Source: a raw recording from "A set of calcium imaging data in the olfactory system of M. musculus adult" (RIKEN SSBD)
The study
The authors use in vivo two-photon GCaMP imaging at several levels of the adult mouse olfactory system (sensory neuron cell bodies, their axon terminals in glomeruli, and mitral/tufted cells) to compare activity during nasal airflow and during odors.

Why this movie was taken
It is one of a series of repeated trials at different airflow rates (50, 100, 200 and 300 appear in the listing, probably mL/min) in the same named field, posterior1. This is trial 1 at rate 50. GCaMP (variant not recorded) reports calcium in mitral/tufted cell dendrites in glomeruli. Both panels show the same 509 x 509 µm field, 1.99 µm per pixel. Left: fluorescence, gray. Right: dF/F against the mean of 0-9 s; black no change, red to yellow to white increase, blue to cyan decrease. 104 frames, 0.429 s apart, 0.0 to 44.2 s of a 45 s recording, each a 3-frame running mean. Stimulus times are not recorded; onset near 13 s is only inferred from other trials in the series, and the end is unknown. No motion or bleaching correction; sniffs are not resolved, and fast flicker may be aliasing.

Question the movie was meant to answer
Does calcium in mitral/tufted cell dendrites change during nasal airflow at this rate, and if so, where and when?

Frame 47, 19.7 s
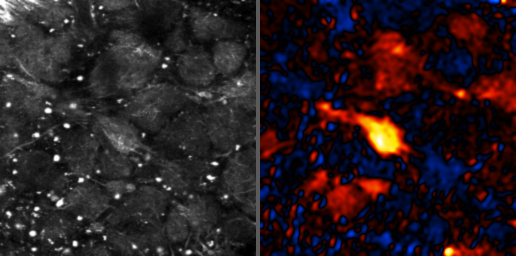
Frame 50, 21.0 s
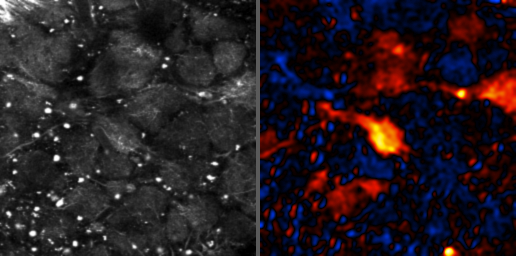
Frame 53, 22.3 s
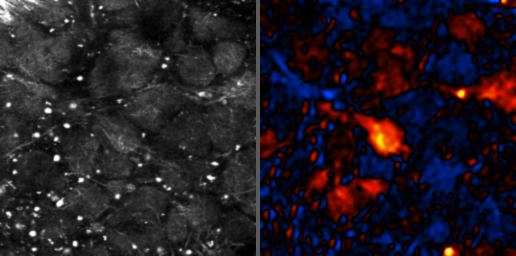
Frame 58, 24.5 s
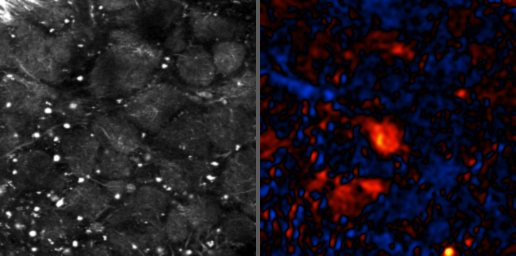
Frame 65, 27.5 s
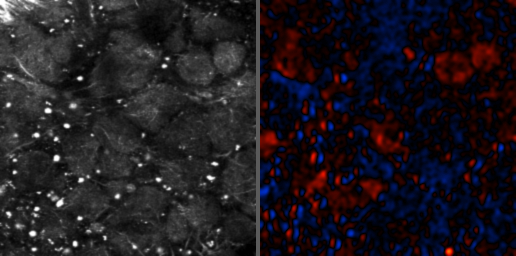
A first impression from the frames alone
A tuft pushed below its mean during the probable airflow stays above its mean for at least 15 s afterwards. Seen: the whole round territory is low at about 19.7-24 s, crosses its mean near 26-27 s, then stays raised with a sharp outline until about 43 s while almost every other tuft is at rest. My notes record the same low-then-high sequence in all trials examined. Established: GCaMP decay and ordinary rebound spiking last about a second or less, far shorter than this. Inference: the flow leaves a lasting gain or input change in this glomerulus, such as slow relief from presynaptic (GABA-B/D2) inhibition of sensory terminals, a sensory off response, or neuromodulation.

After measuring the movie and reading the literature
Smell-bulb spot stays brighter after airflow stops
In all six recordings checked, from one field of view, one spot in a mouse's smell centre lit up briefly when air was probably switched on through the nose, dimmed slightly below normal, then rose above normal about when the air probably stopped and stayed brighter for at least 15 seconds; the cause is untested.

Two tests this claim needs could not be run: there is no trial without airflow, and no record of depth, breathing or stimulus timing. What follows shows a trial-locked sequence; that airflow caused it is inferred.

In the main movie the round tuft jumps 48% at the probable flow onset, falls to about 12% below baseline near 22 s, crosses zero at 26 s, peaks at +15% near 29 s and is still about 8% up when recording ends. The first reader left out the onset jump, which makes adaptation as plausible as inhibition. The same sequence occurs in 6 of 6 trials examined, at four flow rates: late rise 15.8 +/- 3.9%, dip -6.2 +/- 2.5%. All four quadrants take part in every trial, and sham changes before onset are at most 1.7%.

Could handling of the images create it? The 3-frame running mean spans about 1.3 s, too short for a 15 s elevation. The display's baseline (0-9 s mean) could bias its sign, but other baselines give the same answer. The gray panel shows it independently of the dF/F colours. Each movie is one trial at one depth, without projection or trial averaging. The lateral step comes with the dip, not the rise, and little movement follows. A small glomerulus-specific depth change is not excluded.

At rates 200 and 300, 7 of 8 offset estimates fall at 23-24 s, placing the rise just after probable flow end. At rates 100-300, discs that dipped more often stayed bright later (7 of 12, 8 of 11, 13 of 18, against 6-21% of the rest), even when chosen in a different trial; within rate-50 trials this fails. The tuft itself follows neither flow rate nor dip depth, its surround rises slightly too, and at rate 300 its core does not exceed the surround. So 'the dip causes the rebound' is not established.

Release from inhibition or adaptation at flow end is the best account. GABA-B/D2 relief, sensory-neuron OFF responses, bulb circuits, feedback and altered breathing are all untested.

The nearest paper opened, PMC13066794, describes persistent odour OFF responses in the same dendrites, including rebound after suppression. What is left as new is airflow as the stimulus and its rate series, in one field, apparently one animal. The probable source, Iwata et al. 2017, was not readable and may already plot it. A new case of a known kind, of modest interest.

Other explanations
Rivals 2 to 5 split the neural explanation by locus; probabilities are judgements.
1. Motion or glomerulus-specific z change: about 8%. For: a lateral step follows onset in every trial, texture correlation drops slightly, surround rises too. Against: almost no further shift between dip and rise; puncta flat; glomeruli move in opposite directions.
2. Sensory-neuron origin (adaptation or inhibition then OFF rise, or slow relief of GABA-B/D2 presynaptic inhibition): about 35%. For: suppressive M/T calcium responses usually coincide with suppressed glutamate input (PMC8059884). Against: terminals not imaged in the movies available; no direct test.
3. Release from lateral inhibition within the bulb: about 27%. For: dipping areas tend to rise later at rates 100-300. Against: this tuft's dip is no deeper at rates 200-300 when its surround is far more active.
4. Neuromodulation or cortical feedback: about 13%. For: tens-of-seconds duration. Against: opposite signs in different glomeruli.
5. Changed breathing, residual flow or odour in the air stream: about 15%. For: no breathing or flow trace; surround rises with flow. Against: slow rise after strong responders fall; several strong responders end at or below baseline.
6. Slow GCaMP decay: about 1%; excluded in this tuft by the dip below baseline, but able to explain late signal in E, F and I.
7. Neighbour light spread: about 1%; the tuft was dim when neighbours were brightest.

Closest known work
Nearest: PMC13066794 (opened), 'Conserved post-odor dynamics in the olfactory systems of mice and locusts', 2026. Same: two-photon GCaMP in M/T glomerular dendrites; OFF responses in glomeruli suppressed during the stimulus; rebound excitation after suppression named; persistence about 10 s after single odours and through the 50 s interval in blocks; release of inhibition proposed. Differs: odours, 1 or 5 s, awake. Left as new: nasal airflow as stimulus and the flow-rate series, in one field. Its whole-population ON/OFF inversion is not reproduced at rate 50 here (rho +0.11 to +0.25).
PMC8059884 (opened): glutamate onto M/T dendrites; suppression matched pre- and postsynaptically; prolonged increases after odour offset. Odours only.
PMC13116878 (opened): basal glomerular activity partly driven by airflow; no OFF analysis in passages read.
PMC12506969 (opened): airflow detection and bulb inhibition; no lasting M/T elevation in passages read.
PMC11908152 (opened): excitation and suppression in M/T glomeruli with odour concentration; no OFF analysis in passages read.
PMC5719977 (opened): background-odour adaptation; nothing on this in passages read.
PMC6596515 (tried, not available): Wu et al. 2017, airflow-elicited bulb activity; may be closer.

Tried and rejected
Rejected as the cause: in-plane drift, bleaching (wrong sign), saturation, neighbour spread, choice of baseline, ROI radius as the origin of the rise.
Came out against the reading: (a) rebound in the tuft does not scale with flow or dip depth. (b) Not unique: rank 1 of 225 discs at rate 50 but 5, 18 and 37 at 100, 200, 300. (c) Dipping does not predict later rise within rate-50 trials; mean late values there are alike (-0.6 vs -0.7, 0.7 vs 1.0, 2.3 vs 1.9%). (d) ON/late correlation is positive at rate 50 and only weakly negative at 100-300 (-0.15, -0.28, -0.36). (e) Glomerulus D's dip/rebound correlation (Pearson r -0.86, p 0.03) is Spearman -0.77, p 0.07, and falls to r -0.57, p 0.31 without the rate-300 trial: suggestive only. (f) Surround half-ring rises too, and at rate 300 the tuft's core does not exceed it. (g) One of eight offset estimates is 19.3 s.
Earlier overlapping-disc percentages are replaced by non-overlapping counts.
One registration run failed and was replaced. Searches on sensory-neuron inhibition and persistent odour activity were refused for lack of budget.

